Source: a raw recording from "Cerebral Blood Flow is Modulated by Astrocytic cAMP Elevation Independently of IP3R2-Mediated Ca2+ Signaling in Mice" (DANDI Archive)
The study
Astrocytes wrap the brain's blood vessels. The authors ask whether a rise in astrocyte cAMP changes vessel diameter, and whether that needs calcium release through the IP3 receptor IP3R2. bPAC, a bacterial enzyme that makes cAMP under blue light, is expressed in mouse cortical astrocytes by AAV.

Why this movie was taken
It is one of a set of recordings in awake IP3R2 knockout and wild-type mice given the same light pulse; it was not chosen for what it shows. This is a male knockout, about 15 weeks old, awake, with bPAC. Somatosensory cortex is seen from above with a one-photon macroscope. Left: fluorescence of Pink Flamindo in astrocytes (brighter as cAMP rises); vessels are dark and single cells are not resolved. Right: smoothed change from the first 18 s (mid-grey none, white +12%, black -12%). Blue light is on from 18.9 to 19.9 s; an even flash then is light leaking into the camera. The excerpt runs 0 to 119.2 s, 150 frames about 0.8 s apart, each averaging 4 raw frames. Bleaching and motion are uncorrected; blood volume also alters brightness. Scale not recorded.

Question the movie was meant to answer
Does the astrocyte cAMP signal change after the blue-light pulse in a mouse lacking IP3R2, and if so when and where?

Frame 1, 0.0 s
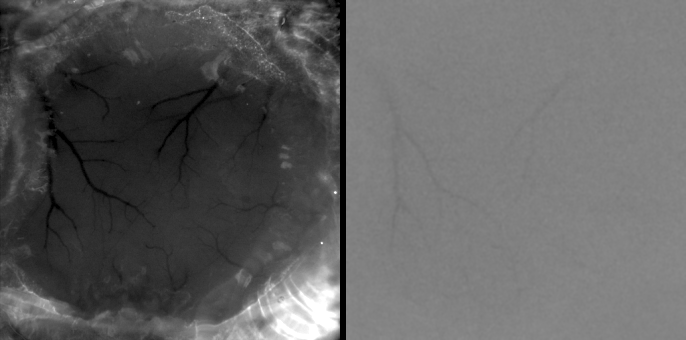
Astrocytes in this cortex tile the tissue and press their endfeet around its blood vessels, so they are placed to influence vessel tone. Their cAMP normally rises when Gs-coupled receptors, such as those for noradrenaline, activate adenylyl cyclase, and it falls as phosphodiesterases break it down. Here bPAC gives the astrocytes a cyclase that blue light can switch on, while Pink Flamindo reports the cAMP as pooled fluorescence from many cells. Because the mouse lacks IP3R2, the main IP3-gated calcium release channel in astrocytes, the pulse tests whether cAMP can still rise when that calcium route is largely missing.

Before the light, the astrocytes are at rest: Pink Flamindo gives a dim, fairly even glow across the exposed cortex, and the change map is almost uniformly mid-grey. Branching surface vessels cross the tissue as dark trees because haemoglobin absorbs light and blood carries no sensor. The larger trunks are faintly darker than their 18 s average, which probably reflects slightly more blood in them at this moment, or a small shift of the awake brain, rather than lower cAMP. The uniform map shows no regional deviation from baseline, but it cannot give the absolute resting cAMP level.

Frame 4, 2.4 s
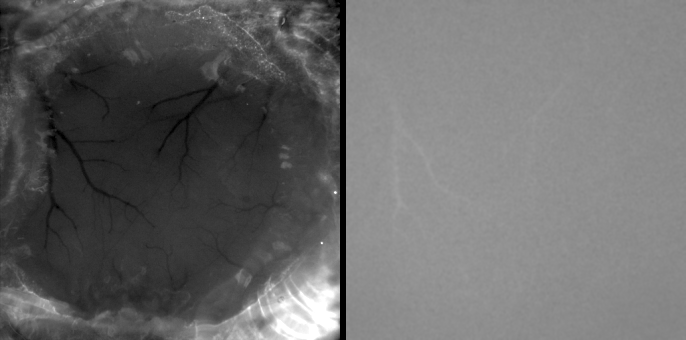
The cortex is still unstimulated, and what fluctuates is more likely its blood than its astrocytes' cAMP. The same large surface vessels that were darker than their average lose that contrast within 0.8 s, turn slightly brighter than average by 1.6 s, and are already fading a little by 2.4 s. A brief fall in the blood they hold would do this, because less haemoglobin absorbs less light. In awake mice, vessel tone and blood volume commonly drift with arousal and movement. The change runs along whole vessels without clear paired bright and dark edges, which argues against a simple sideways shift, though a small focus change could look similar.

The tissue between the vessels also brightens by roughly 1 to 2%, almost evenly. A small blood-volume or illumination change could explain this as well as a slight cAMP rise, so it sets the background against which the bPAC response must be judged.

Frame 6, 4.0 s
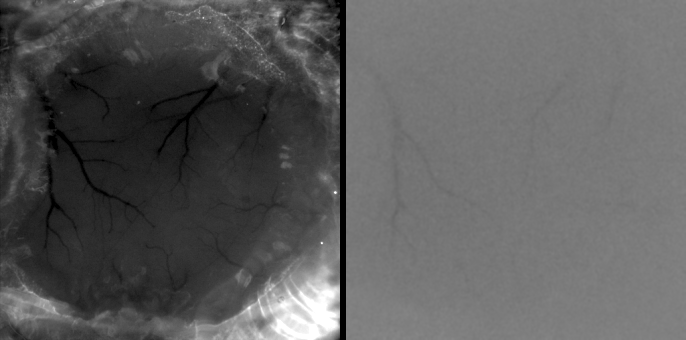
The cortex is still unstimulated, and nothing here indicates a change in astrocyte cAMP. Within 1.6 s the tissue slips from slightly above its baseline to slightly below it, almost evenly everywhere, while the large surface vessels go from brighter than average, through almost no contrast at 3.2 s, to darker than average. Phosphodiesterases would be unlikely to clear cAMP in step across so many astrocytes this fast, since astrocyte cAMP usually changes over seconds to tens of seconds.

Refilling of the vessels with blood could darken both vessels and tissue. However, the earlier preference for blood volume now looks too strong: vessels and whole field swing together, as they would if a small amount of stray light or camera offset came and went, because the same added light is a larger fraction of a dark vessel's signal. A bPAC response should therefore outlast these reversals and exceed their few percent.

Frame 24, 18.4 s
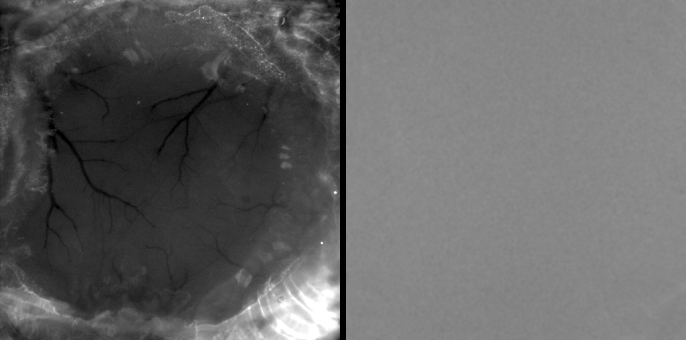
The astrocytes remain at their resting cAMP level up to the light pulse: over these 14 s, Pink Flamindo fluorescence wanders about 1% around its baseline, with no sustained trend and no patch of cortex standing out. Basal adenylyl cyclase and phosphodiesterase activity are probably near balance, and bPAC makes little cAMP in the dark, although a steady leak would be hidden because the baseline is averaged from this same period.

The vessels fluctuate partly on their own. Around 11 s one large lateral tree darkens faintly, the others join weakly by 12 s, and by 13.6 s all have recovered. The brain does not measurably shift, so a small change in local blood volume or oxygenation fits this better than movement. At 18.4 s the tissue, rim and vessels brighten together by roughly 0.7%, without vessel contrast. An illumination change, perhaps a first trace of the blue light itself, could explain that; it is too small and uniform to count as cAMP.

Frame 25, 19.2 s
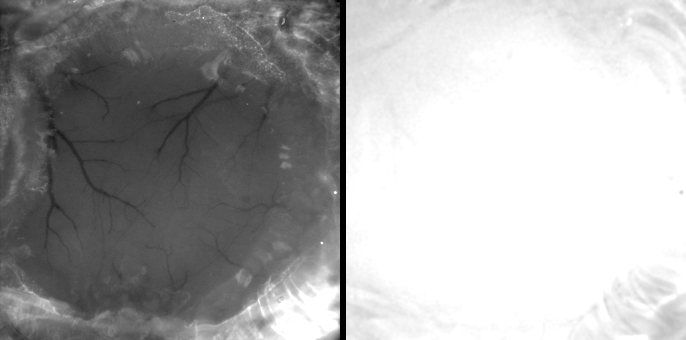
The blue light is now on, so the astrocytes' bPAC should be switching from almost inactive to converting ATP into cAMP: its flavin absorbs the light and releases the brake on the attached cyclase domain within a fraction of a second to seconds. This step needs neither a receptor nor calcium, so the loss of IP3R2 should not block it directly.

The jump in brightness does not show that cAMP, however. The whole cortex brightens past the +12% limit within one frame, and even the vessels, which hold no sensor, turn from near black to grey, as expected from blue light leaking into the camera. The bright surrounding tissue gains less in proportion, partly because added light is a smaller fraction of its signal. Any early Pink Flamindo rise or vessel response is hidden for now; a cAMP response would have to remain after the light goes off.

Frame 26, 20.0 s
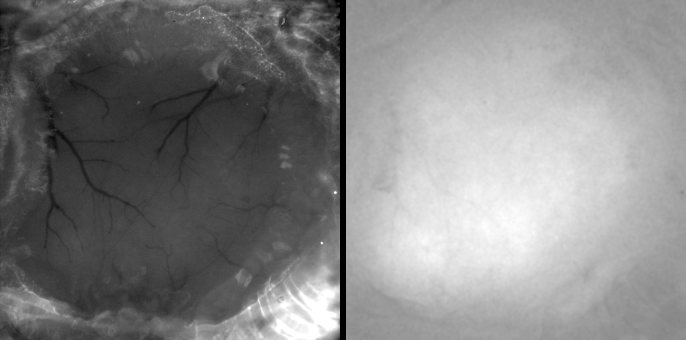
The astrocytes probably now hold more cAMP, made by bPAC during the one-second pulse. With the light just off, the vessels and tissue have returned close to their earlier darkness, yet Pink Flamindo stays roughly 6 to 11% above baseline across the exposed cortex, strongest in one broad region toward its lower half, while the surrounding rim gains only a few percent. The large vessels gain about as much in proportion as the tissue, or slightly less. Leaked light would raise dark vessels most; scattered sensor fluorescence would scale up both alike.

The uneven strength could reflect bPAC expression, sensor expression or where the blue light fell. Because the map appears almost fully formed in the first frame after the light, caution is needed: some mApple-based sensors like this one brighten briefly under blue light without their ligand, and a trace of the pulse may remain. If cAMP is responsible, its production does not require IP3R2; persistence over the coming seconds will be the test.

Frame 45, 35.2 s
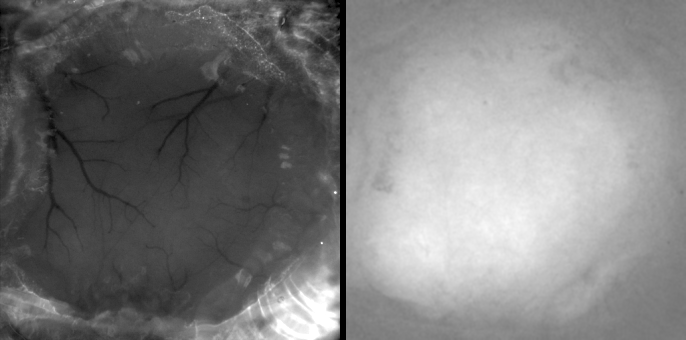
The astrocytes are very probably holding raised cAMP. With the light off, Pink Flamindo climbs by a further 1 to 2% relative to the rim within about 2 s, then stays on a plateau of roughly 10 to 11% in the lower cortex and 7 to 8% in the upper cortex until about 31 s, and has eased by about 1% at 35 s. The responding area widens only modestly. Most of the rim's first few percent is lost by 20.8 s, so it was probably light-related. In another mApple-based sensor such a light effect decays within about 1 s [PMC11095934], and blue light alone raised Pink Flamindo little in cultured cells [PMC5544736], so it hardly explains a plateau this long.

In other work bPAC stays active for roughly 10 to 20 s after illumination, so the plateau probably reflects continued synthesis offset by phosphodiesterases; a sensor close to its limit in the most active cells would flatten it too. The slight widening need not be spread between cells. The rise evidently does not require IP3R2, although a bPAC-free control is still needed. Vessel contrast only flickers faintly, showing no sustained constriction or dilation.

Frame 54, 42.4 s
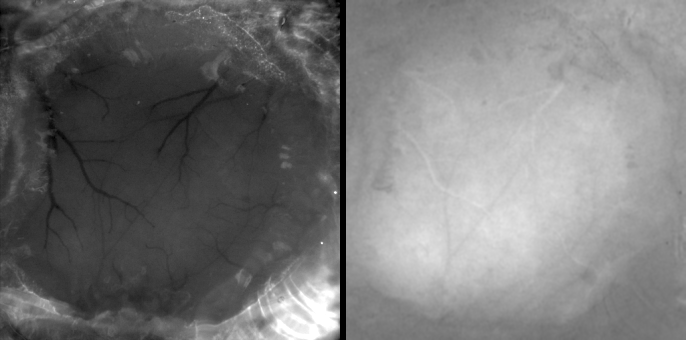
The mouse probably stirs here, and its cortical vessels react while the astrocytes still hold raised cAMP. At 40.0 s the whole cortex shifts slightly and one corner of the surrounding rim begins to brighten, reaching 3 to 4% above its earlier level by 41.6 to 42.4 s. From about 40.8 s the large trees, the darkest vessels in the raw fluorescence, grow brighter than the tissue, although the lateral trunk does not. Meanwhile a thin vessel crossing one of them and an oblique one nearby, both barely visible in the raw image, turn darker, most clearly by 42.4 s.

Opposite changes in neighbouring vessels suggest more than a uniform light artefact. The thin vessels could be arteries dilating, since more blood absorbs more light, and the trees could be veins that hold less blood or better-oxygenated blood. In awake mice, locomotion dilates cortical arteries [PMC7556878] and first lowers haemoglobin in large draining veins [PMC11931294]. Because the movement signs come first, arousal or movement is a likelier trigger than astrocyte cAMP.

Pink Flamindo eases by nearly 2% in both upper and lower cortex. Phosphodiesterases may be overtaking fading bPAC, but extra blood and bleaching would also dim it.

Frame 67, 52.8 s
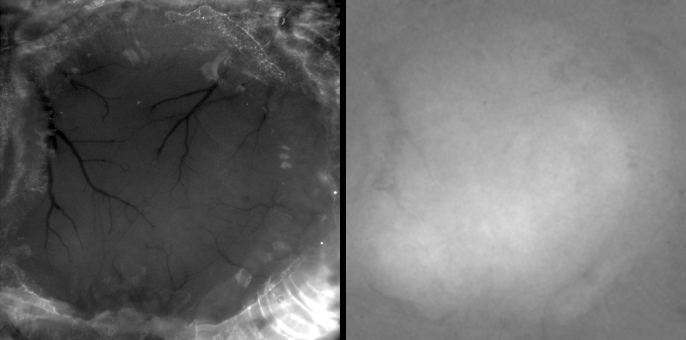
The vessels do not settle into a new state: the swing that began with the probable movement is over within about 5 s. At 43.2 s, as the rim corner settles, Pink Flamindo reaches a brief low of about 4% in the upper and 7% in the lower cortex while the thin vessels that may be arteries are still dark. They lose about half of that darkening by 44 s and the rest by about 45 s. The trees that may be veins stay brighter until about 45 s, and at 45.6 s the lateral tree is darker than its surroundings; only faint contrast remains afterwards. A short arterial dilation during arousal, followed by changing venous blood or oxygen, would fit; sustained control by astrocyte cAMP is not evident.

The astrocytes probably still hold raised cAMP, especially in the lower cortex. Pink Flamindo recovers to about 9% there between 44.8 and 48 s, so some of the previous dip was probably blood absorption, though the rim shared part of it. It then falls by roughly 2% in upper and lower cortex alike, which is a larger share of the weaker upper signal. Phosphodiesterases outpacing fading bPAC would do this, though bleaching may contribute.

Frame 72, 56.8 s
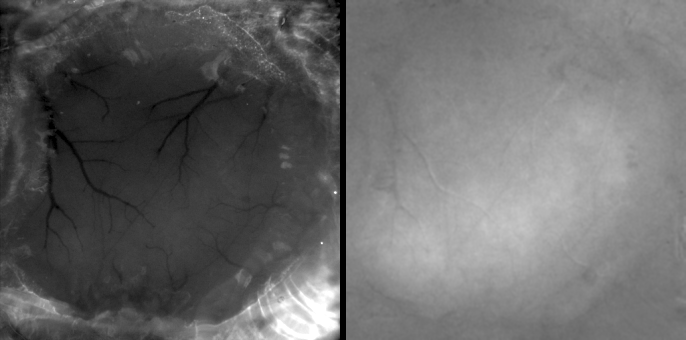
The mouse probably stirs again and the brain shifts slightly under the window, while its astrocytes keep a shrinking but still raised cAMP level. Vessel contrast is nearly absent at 53.6 s. At 54.4 s the whole cortex is displaced, and the shift is largest at 56.8 s; the diagonal branch of the lateral tree brightens with a thin dark edge beside the bright one, clearest at 56.8 s, as displacement would produce. The same corner of the rim that changed at about 40 s brightens by 2 to 3% at 55 s. Blood changes too: the upper tree, perhaps a vein, brightens, and the faint oblique and crossing vessels, perhaps arteries, darken from 56.0 s, about 1.5 s after the shift begins. Arterial dilation during arousal would produce that order.

Pink Flamindo falls by a further 1.5 to 2%, leaving the upper cortex only slightly above baseline and the lower cortex clearly above it. Because the rim has itself sunk about 1%, the upper cortex is still brighter than the rim by more than 2%. Phosphodiesterases probably continue to clear cAMP as bPAC's activity fades, but a drop mostly within the last 0.8 s, alongside movement, cannot all be assigned to cAMP; blood absorption and bleaching could contribute.

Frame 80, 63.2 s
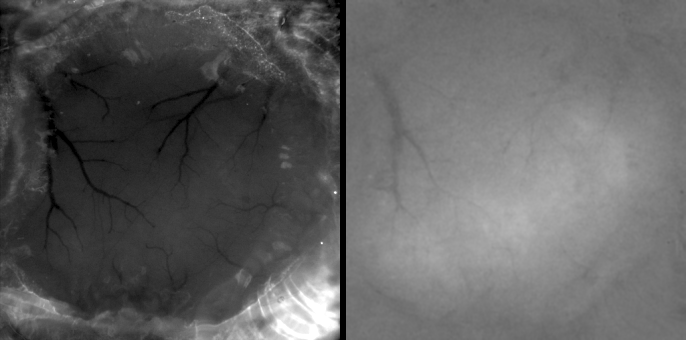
The large vessel trees, perhaps veins, swing from holding less absorbing blood to more, while the astrocytes probably keep some raised cAMP. The upper tree and a thin lateral vessel brighten to about 59 s, fade, and the upper tree brightens again at 60.8 s. By 62.4 s the opposite large lateral tree darkens, and at 63.2 s this is stronger, with fine branches elsewhere following. This darkening fills whole vessels without an obvious bright edge, so refilling or less oxygenated blood fits better than the sideways shift suspected at 56.8 s. The same trees darkened before the light, so spontaneous changes in tone or arousal could suffice, without astrocyte control.

Pink Flamindo falls a little further, leaving the upper cortex near or slightly below baseline and the lower cortex a few percent above it. Because the rim dims too, bleaching or illumination probably contributes; the surviving regional difference is better evidence for lingering cAMP than absolute brightness.

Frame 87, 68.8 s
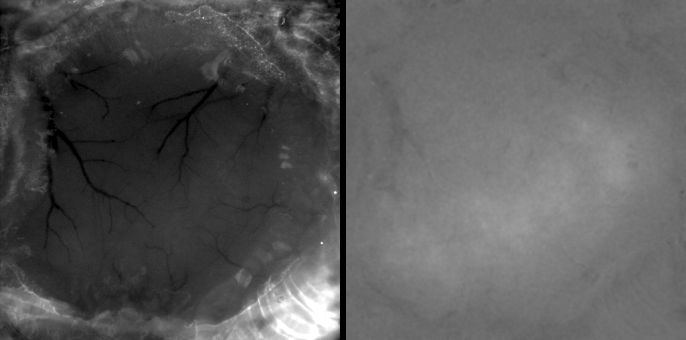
The astrocytes in the lower cortex probably still hold some extra cAMP, about 49 s after the pulse, as phosphodiesterases go on clearing it. Pink Flamindo declines gradually by a percent or two, leaving this broad region only slightly above baseline and the upper cortex slightly below. The rim dims as well, by less than 1%, so part of this loss is probably bleaching or illumination. However, the regional contrast also softens, which is what fading cAMP would add. A reading below baseline need not mean that cAMP has fallen below its resting level.

The vessels show no lasting change of tone. The lateral tree loses nearly half of its darkening, and the fine branches much of theirs, by 64.0 s, and the tree is close to its earlier level by about 65 s before a weaker darkening returns around 68 s. The brain holds nearly the same position throughout, so a new movement is not the cause. The same tree swung as fast before the light, and a brief change in its blood volume or oxygenation remains the better reading. The faint bright edge beside the residual dark branch is what the small standing displacement left since about 54 s would give.

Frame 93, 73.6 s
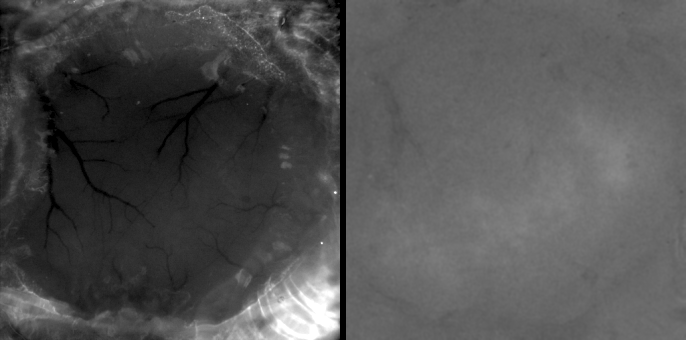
The extra cAMP in the lower cortex's astrocytes is probably still declining, about 54 s after the pulse. Pink Flamindo fades slowly until 72.8 s, then drops by roughly 1% more in a single step at 73.6 s, leaving the lower cortex near baseline and the upper cortex a few percent below it. Phosphodiesterase activity and bleaching can account for the slow part, but neither should dim the whole cortex within 0.8 s. A little more absorbing blood in the tissue, or a small illumination change, fits that step better.

The regional difference survives the step, though weaker, with the lateral part of the responding region standing out most. That patch could hold cAMP longest because more bPAC was expressed or activated there, but uneven sensor expression or a lasting light effect remains possible.

The vessels show no sustained dilation or constriction: the lateral tree and short segments of other branches keep only a faint, flickering darkening.

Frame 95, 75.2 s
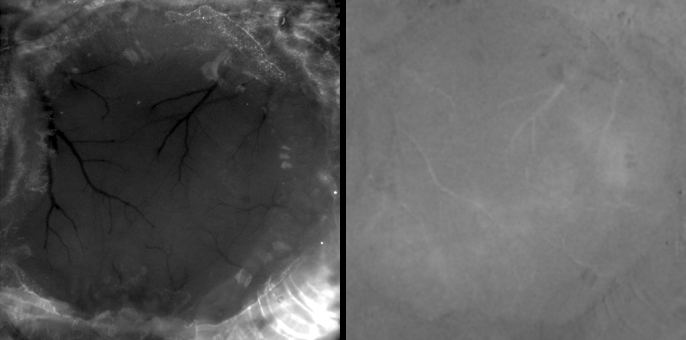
The mouse probably stirs again, and its vessels and the brain's optical state change abruptly, while the astrocytes' cAMP probably just continues its slow decline. By 74.4 s Pink Flamindo brightness more than recovers the one-frame loss at 73.6 s, in the tissue and the rim alike. bPAC, 54 s after its light pulse, should be largely inactive and could not produce such a step within 0.8 s. The whole cortex is displaced further than before, and the same corner of the rim that marked the earlier bouts brightens by 2 to 3%, so movement is the likely cause.

At the same time the upper tree, the diagonal branch of the lateral tree and several thin vessels turn brighter than the tissue and stay so at 75.2 s. In these possible veins, less blood or better-oxygenated blood could do this, as in the bouts near 40 and 55 s; a small change of focus as the brain moves could add to it. Stray light alone fits poorly, because the very dark trunk at the lateral edge does not brighten likewise.

The lateral patch still stands slightly above the rest of the cortex, so lingering cAMP there remains possible.

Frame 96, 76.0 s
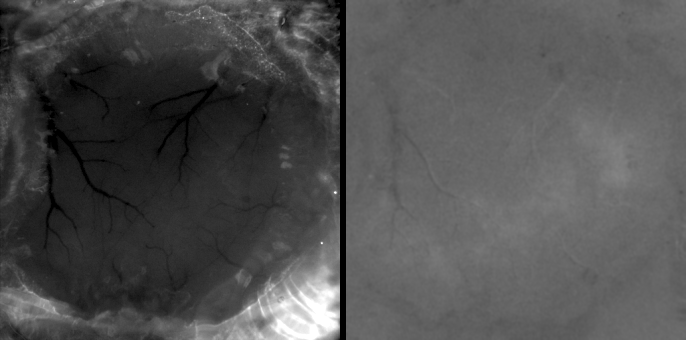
The brain is still moving under the window after the mouse stirred, and its astrocytes' cAMP need not have changed with it. The cortex is now displaced further than in any earlier frame. Along the diagonal branch of the lateral tree, which was bright across its width at 75.2 s, a dark edge runs beside a bright one, as such a displacement would produce. The upper tree loses more than half of its brightening, leaving faint, similarly paired lines, and the lateral trunk and its lower fork darken more broadly, so some refilling with blood probably accompanies the movement.

Pink Flamindo dims by about 2% across the upper and lower cortex within 0.8 s, and most of the rim by about 1%; phosphodiesterases would hardly clear cAMP in such a uniform step. The cortex also dipped just after the bouts near 40 and 55 s, so a brief rise in cortical blood during arousal may account for the part that exceeds the rim. The lateral patch stays brighter than its surroundings through this drop, so its contrast does not depend on the overall light level, and lingering cAMP there remains possible but unproven.

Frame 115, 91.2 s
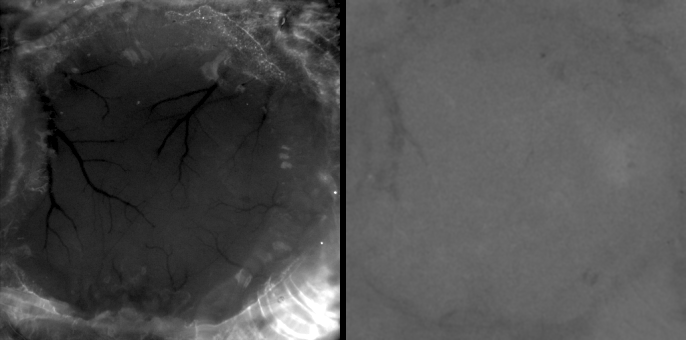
The astrocytes have probably cleared most of the cAMP made by bPAC, about 71 s after the pulse. After a slight recovery at 78.4 s, Pink Flamindo in the lower cortex sinks gradually until it nearly matches the upper cortex, which changes much less, and only a faint lateral patch still stands out, by somewhat less than 1%. Uniform bleaching should dim both regions in similar proportion, so this convergence fits phosphodiesterases removing cAMP while bPAC is inactive. It also argues against a permanent light effect on the sensor, though not a slowly reversing one. The shared level a few percent below baseline, seen in the rim too, probably reflects bleaching or illumination rather than cAMP below rest.

The vessels make one more movement-like swing. At 87.2 to 88.0 s the same corner of the rim brightens as in earlier bouts; the upper tree and diagonal branch brighten at 88.0 s, the cortex dips by about 1.5% by 89.6 s as the lateral trunk darkens, and most of this has gone by 91.2 s. Brief blood changes during arousal would fit that order. The trunk stays somewhat darker in most frames and the brain keeps a small displacement, so slightly more blood there, or the shift itself, is possible.

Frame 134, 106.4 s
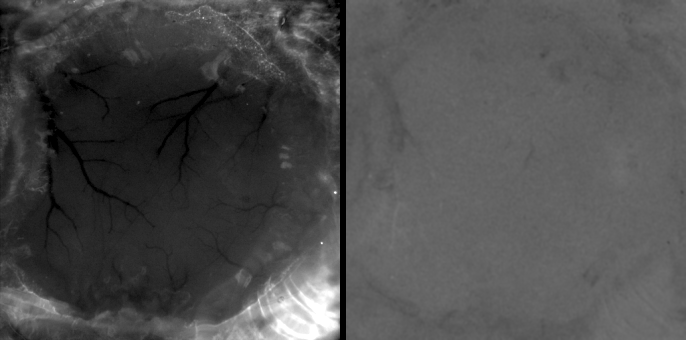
The astrocytes have probably returned close to resting cAMP by about 86 s after the pulse: the upper and lower cortex stay nearly matched, with no second Pink Flamindo rise. The lateral patch outlasts several changes in overall brightness but is hardly distinct by 106.4 s, as slow clearance by phosphodiesterases would allow. It lies beside fixed bright marks, however, so a local optical effect could contribute.

The vessels make another transient swing around a probable movement. The cortex shifts from 94.4 s, the large trees brighten from 95.2 s and most at 96.0 s, along with the tissue and the same corner of the rim, and the whole cortex then dims by about 2% in one step at 97.6 s as the lateral trunk darkens. The trees fade gradually, leaving only traces by 101.6 to 104 s. Less or better-oxygenated blood in these possible veins, followed by more blood in the cortex, would fit arousal, although the rim dims too. A distal piece of the upper tree's descending branch stays slightly dark, and so does the lateral trunk in most frames. Slight extra blood or the small lasting displacement could explain both, so sustained cAMP-driven dilation is not shown.

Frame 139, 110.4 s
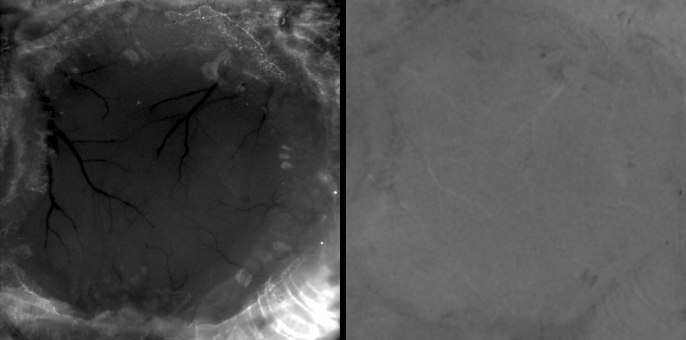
The astrocytes' cAMP shows no new change and is probably near rest, about 90 s after the pulse. Pink Flamindo stays nearly matched between the upper and lower cortex, and its slight overall brightening by 110.4 s is shared by the rim, most strongly at the same upper lateral corner that marked earlier bouts, so movement explains it better than new synthesis. The lateral patch is barely visible.

The large trees brighten again, faintly from 108.0 s and most clearly at 110.4 s. Better-oxygenated or less blood in these possible veins could contribute, but the cortex is displaced most at 108.8 s, when a thin dark line accompanies the bright diagonal branch and a descending branch of the upper tree is bright above and dark below. Displacement therefore explains part of the pattern. The lateral trunk lightens briefly at 106.4 s but is darker again in the following frames, so slightly more blood there, or the standing displacement, remains possible. A sustained change in vessel tone remains undemonstrated.

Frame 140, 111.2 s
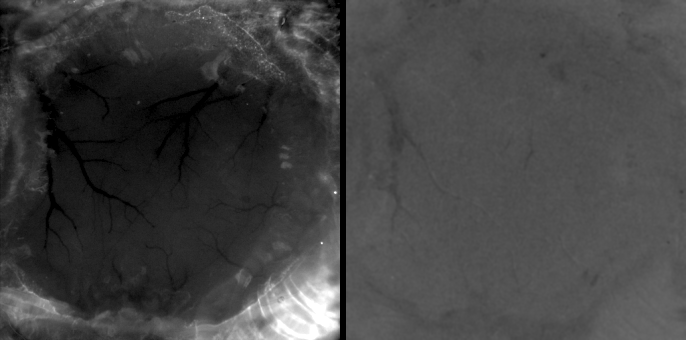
The cortex darkens abruptly just after the mouse probably stirred, while its astrocytes' cAMP stays near rest. Pink Flamindo dims by roughly 2% across the upper and lower cortex alike within 0.8 s, and the rim dims too, in most places by about half as much. Phosphodiesterases, with little extra cAMP left to clear, would hardly produce such an even step.

The large vessels all change toward darker relative to the tissue: the upper tree loses most of its brightening, a distal piece of its descending branch darkens, and the lateral trunk and its fork darken again. A dark edge beside a bright one along the diagonal branch points to some displacement, and the brain has indeed moved slightly. Extra absorbing blood could contribute, as could a loss of stray light, which takes a larger fraction from dark vessels. A similar drop, as tissue and vessels darken just after a movement-like brightening of the rim corner, appeared near 43, 57, 76, 90 and 98 s. It therefore looks like a recurring state of the awake brain, probably linked to arousal, and is unlikely to be a late cAMP-driven vessel response.

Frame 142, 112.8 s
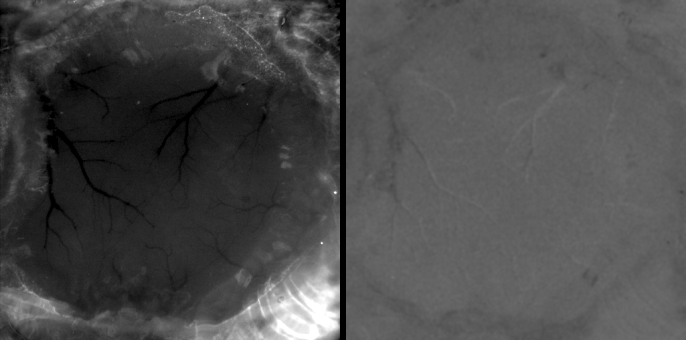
The cortex recovers most of the brightness it lost at 111.2 s, while its astrocytes' cAMP stays near rest. Pink Flamindo regains about 1.6% in two steps over 1.6 s, evenly in the upper and lower cortex and partly in the rim. Local bPAC synthesis would not be expected to brighten the rim as well, and the enzyme should be inactive by now, about 93 s after the pulse.

The upper tree, the diagonal branch and several thin vessels brighten beyond the tissue, faintly at 112.0 s and clearly at 112.8 s. Less blood, or better-oxygenated blood if these are veins, could contribute. The brain itself has not swung back: it is displaced further at 112.8 s than in any earlier frame. One distal piece of the upper tree's descending branch stays dark while the parts above and below it brighten, which fits that displacement better than emptying of the whole vessel. The very dark lateral trunk does not brighten likewise, so added stray light alone is again insufficient. Such quick reversals show no sustained change in vessel tone.

